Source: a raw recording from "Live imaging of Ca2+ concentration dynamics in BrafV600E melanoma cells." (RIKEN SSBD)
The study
The authors ask what triggers Ca2+ transients in mouse tumour cells, which they use as a proxy for prostaglandin E2 secretion. The archive holds intravital two-photon movies, recordings of cultured cells and whole-mouse bioluminescence.

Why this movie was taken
It is one of a series from six dishes of parental or Tbxa2r-knockout (no thromboxane A2 receptor) cells, filmed in sequence as medium and then receptor agonists were added. Here, serum-starved parental BrafV600E mouse melanoma cells expressing GCaMP6s receive 100 nM I-BOP, a thromboxane A2 receptor agonist. The moment of addition is not recorded (inferred: around the start). The same dish had medium about 8 min and 10 nM I-BOP about 4 min before, with no recorded washout. Wide-field, 40x; 19 frames about 10 s apart (4 s exposure), 0 to 180 s; 0.568 µm per pixel. Left: GCaMP6s in grey, brighter when cytosolic Ca2+ rises. Right: dF/F, black (0) through red and yellow to white (1 or more), relative to each pixel's 20th percentile, with field-wide brightness changes subtracted. Movement and focus shifts also appear there; a rise lasting the whole movie does not. Images are binned 5 x 5 and lightly smoothed.

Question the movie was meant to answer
Does cytosolic Ca2+ in parental cells change during exposure to 100 nM I-BOP, and if so, in which cells and when?

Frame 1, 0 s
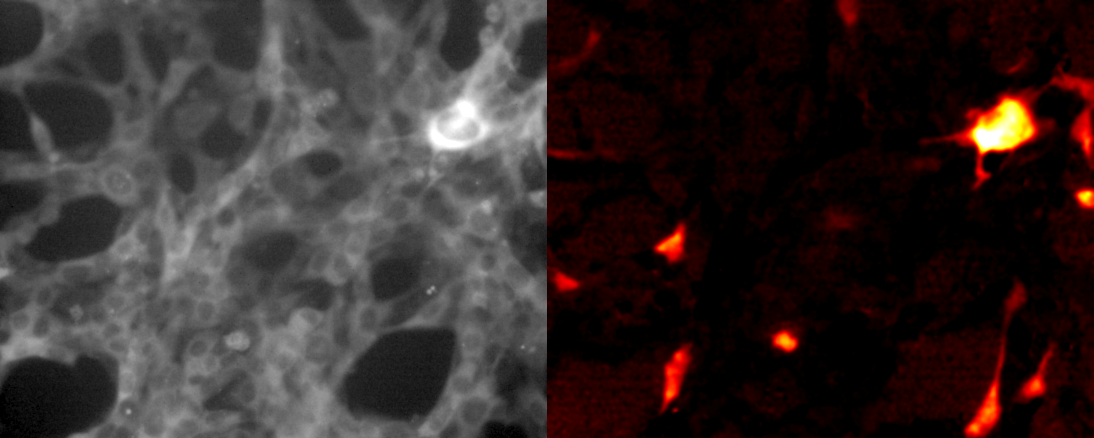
Serum-starved BrafV600E melanoma cells form a crowded, nearly continuous network around cell-free gaps, and GCaMP6s in their cytosol reports free Ca2+. The thromboxane A2 receptor is known from other cells to couple mainly through Gq: phospholipase C makes IP3, the endoplasmic reticulum releases Ca2+, and entry across the plasma membrane can prolong the rise. Pumps then clear it. High Ca2+ can activate cytosolic phospholipase A2, which frees arachidonic acid for prostaglandin E2 synthesis, hence the use of Ca2+ as a proxy. I-BOP at 100 nM tests whether this receptor can drive that signal here.

At this moment Ca2+ is raised in only a minority of cells. The strongest signal fills one cell's body and extends into its thin processes, so the rise is cell-wide; in the raw image the cytosol glows around a dimmer centre, probably the nucleus. Under ten or so scattered, mostly elongated or small cells show weaker rises, while most of the sheet, including cells close to the brightest one, stays near its reference level. These cells may be firing spontaneously, still responding to 10 nM, or already answering the new dose; with the addition time unrecorded, this frame cannot separate them. A lasting elevation elsewhere would also be hidden in dF/F.

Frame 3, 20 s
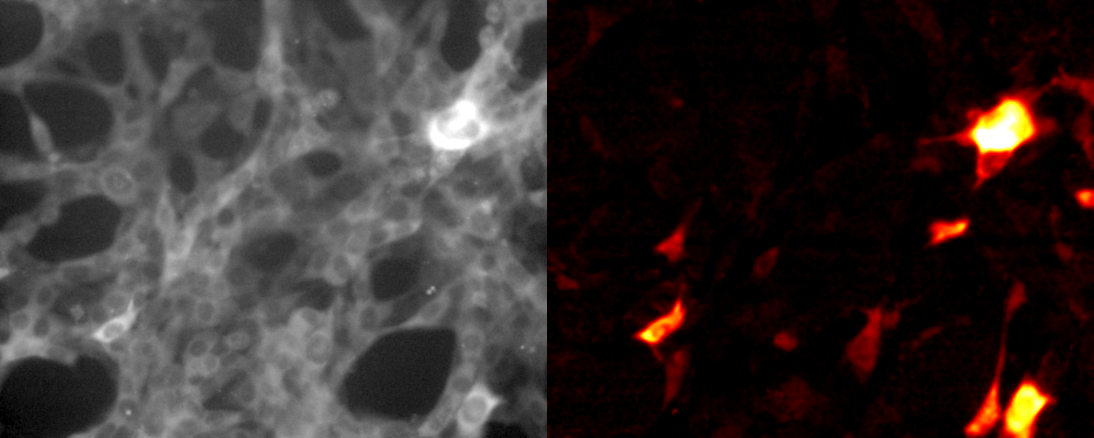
Individual cells are starting and ending Ca2+ rises while most of the sheet stays quiet. By 10 s, GCaMP6s has begun to brighten in a spindle-shaped cell beside a gap and in a polygonal cell near the large gap. Both are much brighter at 20 s, so their rises take roughly 10 to 20 s and fill the cell body. A small compact cell has also switched on by 10 s, while a broader one climbs more weakly. The brightest cell stays high, as does a tapered cell at the field's edge beside the large gap, whose long process ends in a small swelling that is raised too. Continuing release or entry probably holds these up.

At least five other scattered cells hold their signal at 10 s, then all lose half or more of it by 20 s. Pumps could clear Ca2+ that fast. The cells around them stay equally sharp, so a focus shift is unlikely, although one cell is rounded and perhaps loose and may have moved. Because these cells were already raised at the first frame, their shared fall may point to a shared start just before filming, possibly the addition itself or the handling.

New starters are scattered, with no spreading wave. This could be I-BOP acting on cells of differing sensitivity, or spontaneous activity; the frames do not decide.

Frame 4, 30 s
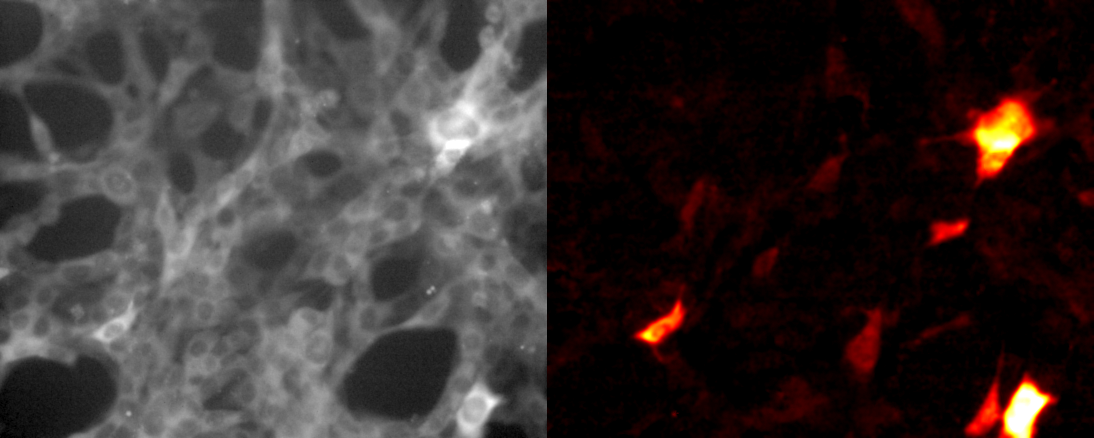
The brightest cell is now clearing Ca2+ while the tapered body pressed against it fills. GCaMP6s dims across most of the larger cell but brightens in the smaller one, which was already weakly raised at 20 s and had its own dim centre, so it is probably a separate neighbour. The bright band where they meet may be overlapping cytoplasm. IP3 or Ca2+ could have passed through gap junctions, or a released factor could have acted locally, but one pair could also coincide by chance.

Elsewhere the cells keep separate schedules. The polygonal cell beside the gap climbs further, whereas the spindle-shaped cell that started with it is already slightly dimmer, and two small cells also fall. Pumps are probably outpacing release and entry in these cells, so their rises are transient. Only faint new signals appear, and most of the sheet stays quiet, giving no sign of a synchronous I-BOP response.

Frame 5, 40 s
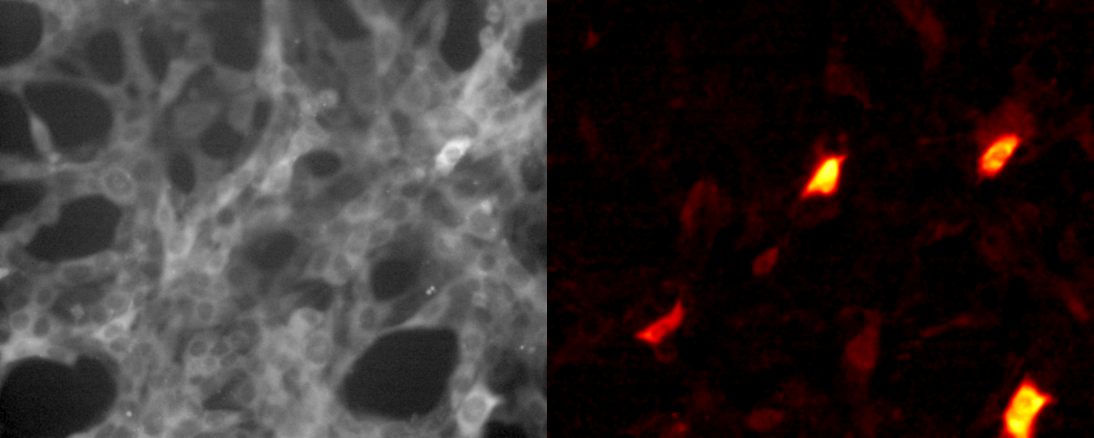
The large, formerly brightest cell has now cleared most of its Ca2+: its body and thin process fall to a faint residue in 10 s, so pumping has outrun release and entry. The neighbour against it stays high and stands out as a complete oval cell with a dim centre, probably its nucleus. This confirms two separate cells. The bright band at 30 s lies within the neighbour's outline, which fits overlapping cytoplasm. Their staggered timing still allows local coupling, but does not show it.

In the middle of the sheet, a compact tapered cell that was only weakly raised at 30 s jumps to strong GCaMP6s signal throughout its body. Such a steep rise suggests regenerative release from the endoplasmic reticulum, though entry could contribute. Its immediate neighbours stay low.

Meanwhile the polygonal cell passes its peak, the narrow cell beside it and a small cell drop almost to reference, and the spindle-shaped cell keeps fading. Ca2+ activity remains sparse and asynchronous, so these events still cannot be assigned to I-BOP.

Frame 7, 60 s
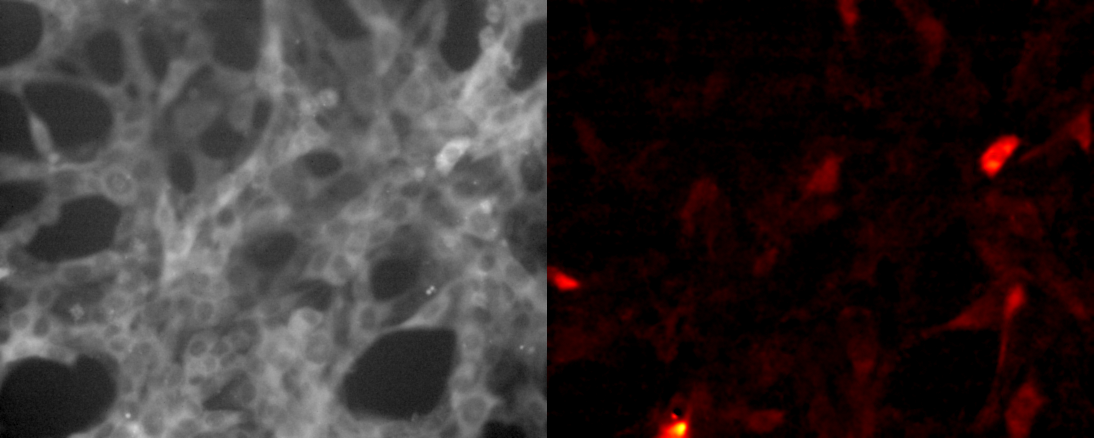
Ca2+ clearance now dominates in the strongest cells, at different speeds. The tapered cell in mid-sheet holds its peak through 50 s, then falls to a weak residue by 60 s, so its transient lasts only about 20 s. Release probably ended abruptly, leaving pumps unopposed. The polygonal cell loses most of its signal by 50 s and keeps fading, and the spindle-shaped cell nears reference. The oval cell declines more slowly, probably because some release or entry continues.

New, mostly weaker rises replace them. At the large gap, the swelling at the far end of the long process relights by 50 s while the tapered body, which cleared by 40 s, is still dark. By 60 s the signal has extended down the process and the body is just above reference, so Ca2+ seems to be moving from the swelling toward the body, by diffusion or regenerative release. An adjoining elongated cell brightens only faintly, and local signalling or chance could link them. A small cell at the opposite field edge, raised at 0 to 10 s and then cleared, rises again by 60 s to its former strength. A cell at the lower edge fires strongly at 50 and 60 s in the raw image too; a moving speck lies beside it but does not account for the rise.

Turnover continues without a sheet-wide response to I-BOP.

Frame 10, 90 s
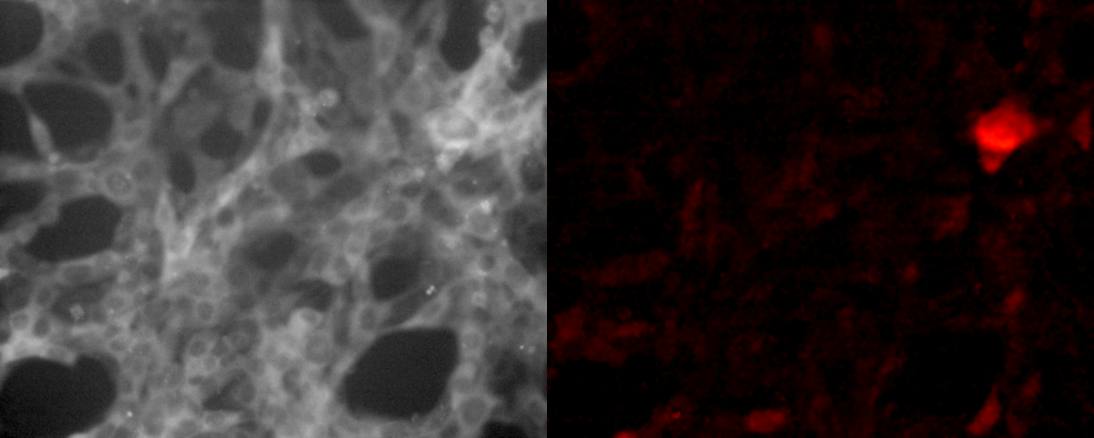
Cells that fired at the start of the movie are now firing again. At the large gap, the tapered cell at the field's edge fills abruptly by 70 s, stays strong at 80 s and drops to a residue by 90 s. Its body, process and end swelling match the structure raised from 0 to 30 s and cleared by 40 s, so its stores recovered within about 40 s. The swelling and process were raised before the body, and the swelling dims as the body fires. Ca2+ or IP3 arriving along the process could therefore have triggered this event, either inside one long cell or from a touching neighbour; 10 s sampling cannot show which.

The oval cell clears slowly through 80 s. Then, within 10 s, GCaMP6s brightens across a broad body overlapping it, in the position and outline of the large cell that cleared at 40 s. If that cell is firing again, its stores too have refilled, which suggests oscillation. Its alternation with the oval cell is compatible with local coupling, without proving it.

The small cell at the opposite edge ends its second rise by 80 s. Most weak rises fade, while a small cell near the lower edge stays slightly raised. The sheet remains mostly quiet, still without a collective response to I-BOP.

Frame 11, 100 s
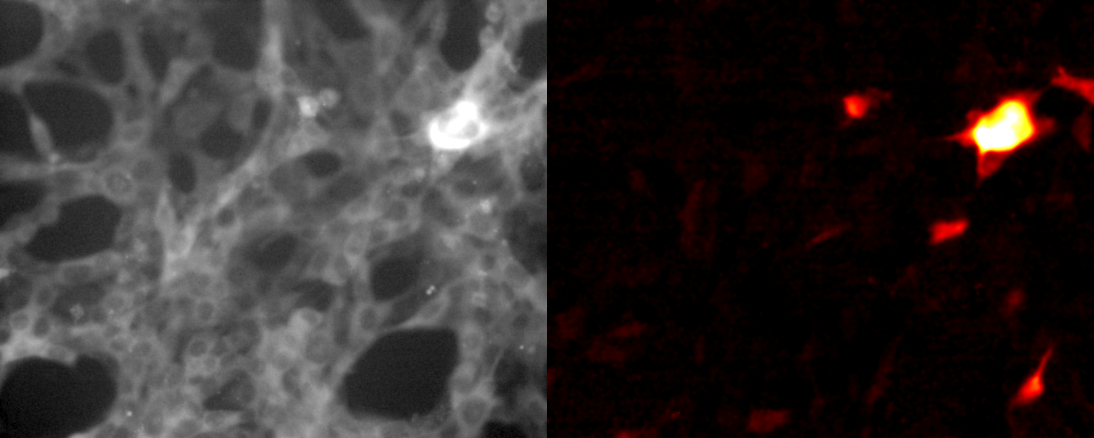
Four cells that were active together at 10 s are active together again, after clearing in between. The broad cell beside the oval one fires a full Ca2+ transient: the moderate rise at 90 s becomes one of the strongest GCaMP6s signals in the field within 10 s. Its body outline and thin processes match those of the large cell that cleared by 40 s, so this is the same cell releasing Ca2+ a second time. A slow start followed by a steep rise fits Ca2+ sensitising IP3 receptors to further release, though entry could contribute. The oval cell stays near its low level, so the two are not high together.

The compact cell below the pair, the cell with a process near the large gap, and an elongated cell at the field's edge all switch on in the same 10 s, each with the shape it showed in the first 20 s. Roughly 90 to 100 s separates their rises. They lie tens of micrometres or more apart with quiet cells between them, so no travelling wave is seen; similar recovery times after firing near the start, a shared diffusible factor or chance could explain the timing. The tapered cell, on a shorter interval, loses its residue meanwhile.

A rounded cell above mid-sheet also brightens in place, so it is probably a real rise. Activity has picked up modestly, yet most of the sheet stays quiet, and an I-BOP effect remains unproven.

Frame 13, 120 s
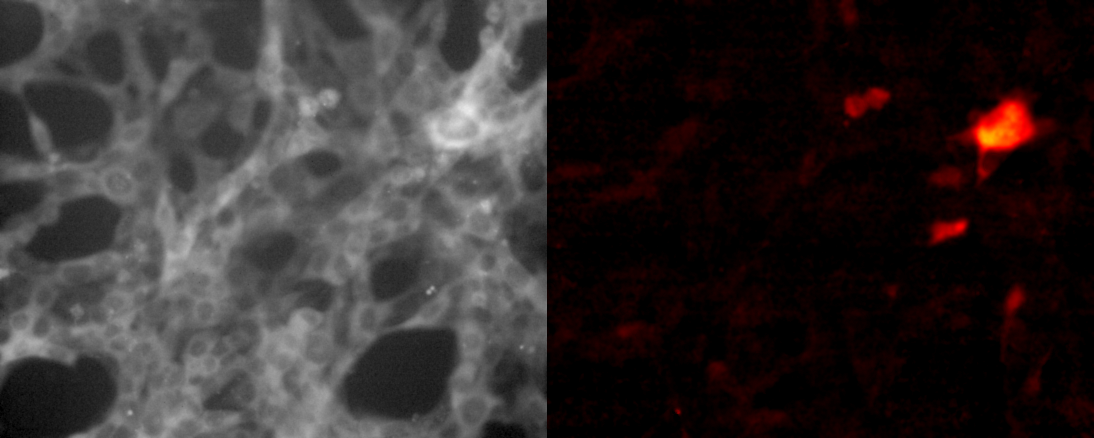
Ca2+ clearance takes over again as the latest transients end nearly together. The broad cell beside the oval one holds its peak through 110 s, then loses about half its GCaMP6s signal by 120 s, though its body stays moderately raised. Over those same 10 s, the compact cell below falls from its 110 s peak, the cell with a process near the large gap drops to a faint residue, and the elongated edge cell returns to reference.

Pumps probably outpace release and entry once IP3 receptors close. Surrounding cells stay equally sharp, so a focus shift is an unlikely cause. Because these cells are separated and started within about 10 s of each other, their joint fall may just reflect similar transient lengths.

The swelling at the end of the tapered cell's process rises again by 110 s and stays raised, this time without the tapered body. It can therefore signal on its own, which suggests a separate, touching cell or an independent compartment. A faint new signal appears between the broad and compact cells at 120 s. The rounded cell's partner brightens in place 10 s after it, then both dim, as expected of two neighbouring cells firing in turn. Activity is still sparse, with no collective I-BOP response.

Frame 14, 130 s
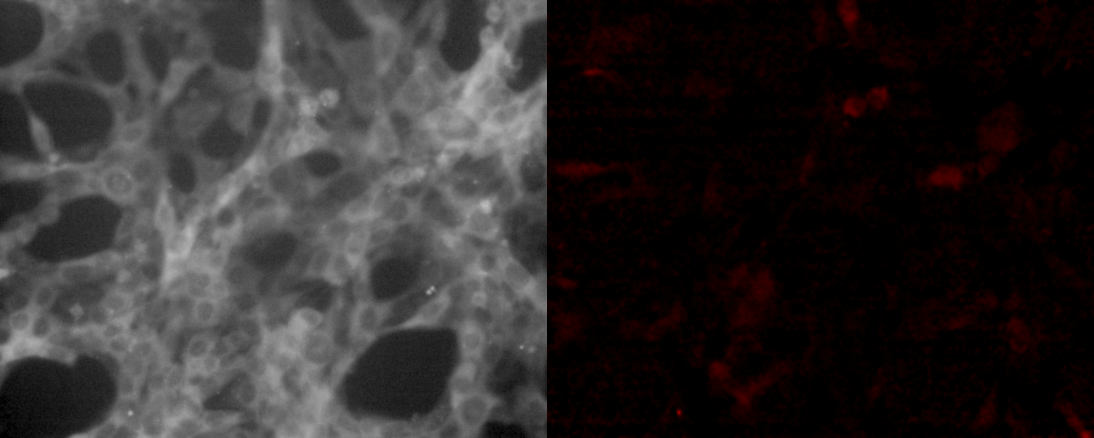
The sheet is at its quietest so far, because the remaining strong transients have ended and no strong new one has begun. The broad cell beside the oval one drops to a faint residue in 10 s, and its bright body disappears from the raw image while surrounding cell outlines stay similarly sharp. That favours Ca2+ clearance over a focus shift. From its moderate rise at 90 s, its second transient lasted about 40 s, similar to the 30 s or more for which it was raised at the start and longer than the mid-sheet tapered cell's roughly 20 s, probably because release or entry continued longer.

The compact cell below it returns to reference, and the swelling near the large gap loses nearly all its signal. The faintly raised cell between the broad and compact cells persists at about the same level and has not fired strongly.

Weak signals at the left edge and lower middle are too faint to call transients. If I-BOP was present throughout, it is not sustaining visible transients across the sheet. Human thromboxane receptors expressed in other cells lose Ca2+ responses after agonist exposure (PMC2680961), so desensitisation could contribute; so could the resting phase between repeated rises, since several of the cells that went quiet together had started together, or simple chance.

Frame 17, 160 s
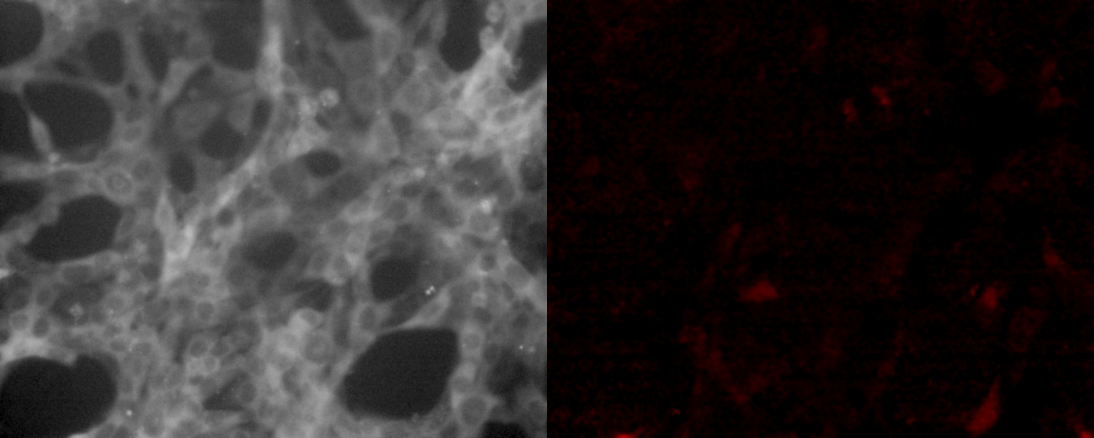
The tapered cell at the field's edge beside the large gap breaks the lull with its third Ca2+ transient of the movie. Its body and the base of its process fill by 140 s; by 150 s the body peaks and GCaMP6s lights a thin continuous process, the whole structure about 80 micrometres long, ending in the small swelling. By 160 s the process is back near reference and the body retains a residue. Here the body leads and the swelling follows, the reverse of 50 to 70 s. Release probably starts in the body this time and travels outward by diffusion or regenerative release, with pumps clearing the thin process quickly. The swelling has also risen without the body, so it may be a contacted neighbour, though it could still be the cell's own far end.

The same outline was raised at 0 to 30 s and 70 to 80 s, and this rise starts about 70 s after the second, with similar strength and a similar duration to that one. Three rises in one cell make oscillation likely, although the start of the first was not filmed.

A small cell near the swelling brightens weakly as the transient ends, but shifting bright specks beside it could contribute. A small triangular cell nearer mid-sheet stays weakly raised from 150 s. Repeat firing in one cell still does not distinguish I-BOP from spontaneous activity.

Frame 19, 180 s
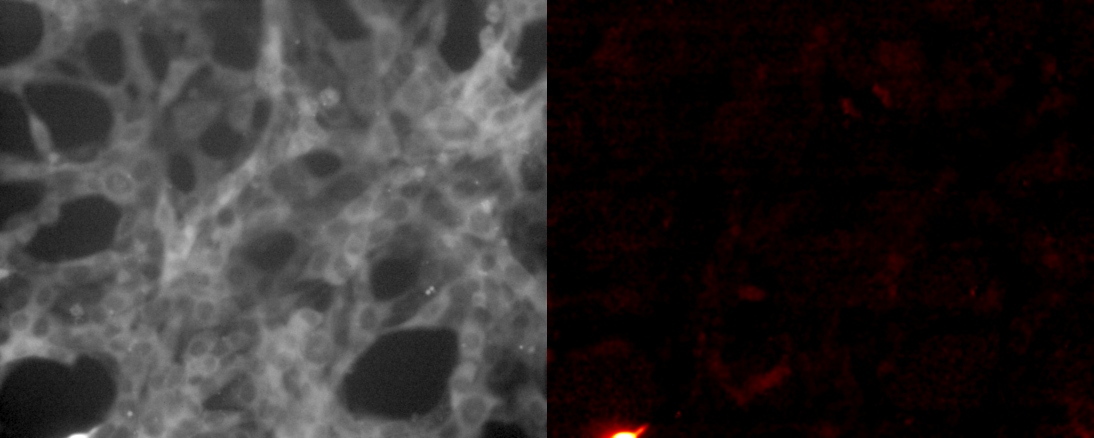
One cell at the lower edge, beside the left-hand cell-free gap, ends the movie with one of its strongest Ca2+ rises. It had been weakly raised at about 70 to 100 s and then settled. GCaMP6s is faintly raised there again at 160 s, brighter at 170 s, then reaches the top of the dF/F scale by 180 s along a body and tapered process, and the raw image brightens too. A slow start and steep finish again fit Ca2+-sensitised release from the endoplasmic reticulum, though entry could contribute. The field edge cuts the cell off, and its decay is not recorded. The faint signal over the neighbouring gap is probably its glare.

Elsewhere clearance prevails: the tapered cell at the large gap is back at reference by 170 s, and the triangular cell fades gradually. A curved, elongated cell in the lower middle brightens only weakly.

Over these 180 s, Ca2+ changes in scattered cells, at least six of them more than once, with no collective rise across the sheet. Activity is densest in the first 20 s and partly returns at 100 to 110 s. Without this dish's own baseline or the addition time, 100 nM I-BOP cannot be shown to cause it.

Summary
GCaMP6s reports cytosolic Ca2+ in a crowded sheet of BrafV600E melanoma cells. I-BOP is expected to act through the thromboxane A2 receptor, Gq and IP3 to release Ca2+ from the endoplasmic reticulum, and pumps then clear it. The movie shows only the Ca2+, not these steps.

About ten scattered cells are raised at 0 to 10 s, one broad cell most strongly, and at least five of them dim together by 20 s. By 40 s the broad cell has largely cleared, while an oval neighbour, a polygonal cell and a mid-sheet tapered cell are high. A tapered cell beside the large gap, raised from 0 to 30 s, fires again at 70 to 80 s and at 140 to 150 s. At 100 to 110 s the broad cell, a compact cell, a cell with a process and an elongated edge cell, all active at 10 s, are active together again. At 130 s the sheet is almost silent, and afterwards only the gap-side cell and a lower-edge cell (peak 180 s) fire strongly. Most of the sheet shows no clear transient.

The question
The movie answers this partly. Ca2+ does change during the recording, in a scattered minority of cells: the broad cell (0 to 30, 90 to 120 s), oval cell (20 to 80 s), polygonal cell (20 to 50 s), mid-sheet cell (40 to 50 s), gap-side cell (0 to 30, 70 to 80, 140 to 150 s) and lower-edge cell (160 to 180 s), with smaller cells besides. Cells above 20% dF/F number about ten at 0 to 10 s, five at 100 to 110 s, none at 130 s and at most one later. No frame shows a collective transient. The sheet and its cell-free gaps brighten together by roughly 15% of displayed signal in the cells over the first 70 s; this is subtracted from dF/F and drift of similar size occurs in the medium and knockout movies, so it is probably optical, but a small shared Ca2+ change could hide in it.

Whether I-BOP causes the events is not answered. Two sister parental dishes at 100 nM also have many of their transients in the first 30 s, and one medium-only movie of a sister dish has no clear transient, which fits an early agonist effect. Yet another sister dish fires strongly before any addition, and one cell there fires both then and under 100 nM, so some activity is spontaneous. A knockout dish at 10 nM shows few cell rises, but it has fewer cells and a different dose. The addition time is unknown, 10 nM came earlier without recorded washout, and this dish's own baseline was not compared.

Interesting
1. At least six cells fire repeatedly, about 60 to 100 s apart, while most stay quiet, and the gap-side cell fires three times. A few cells may be oscillators with more receptor or more excitable stores. Repetition in the same outlines is sure; its cause is unknown. Other melanoma cells, driven by mutant Gq/11, also oscillate slowly, about 0.2 per minute (PMC12450637). Longer recordings with single-cell tracking, then Gq inhibition or store depletion, would test this.

2. Four cells active together at 10 s are active together again at 100 to 110 s, and two neighbouring rounded cells fire 10 s apart. At the gap-side cell, the swelling on its process rises before the body at 50 to 70 s, after it at 140 to 150 s, and without it at 110 to 120 s. Shared recovery times, gap junctions or a released factor could explain these timings. Confidence is low, since few cells are involved. Test many pairs against shuffled timings, use confocal imaging, and block connexins or purinergic receptors.

3. Visible activity falls from about ten cells at the start to none at 130 s, with isolated strong events afterwards. Decay of a response to the addition, receptor desensitisation or recovery from handling could explain this. Confidence in the cause is low, because the start was not filmed. Compare vehicle with I-BOP in fresh dishes, with the addition time recorded.

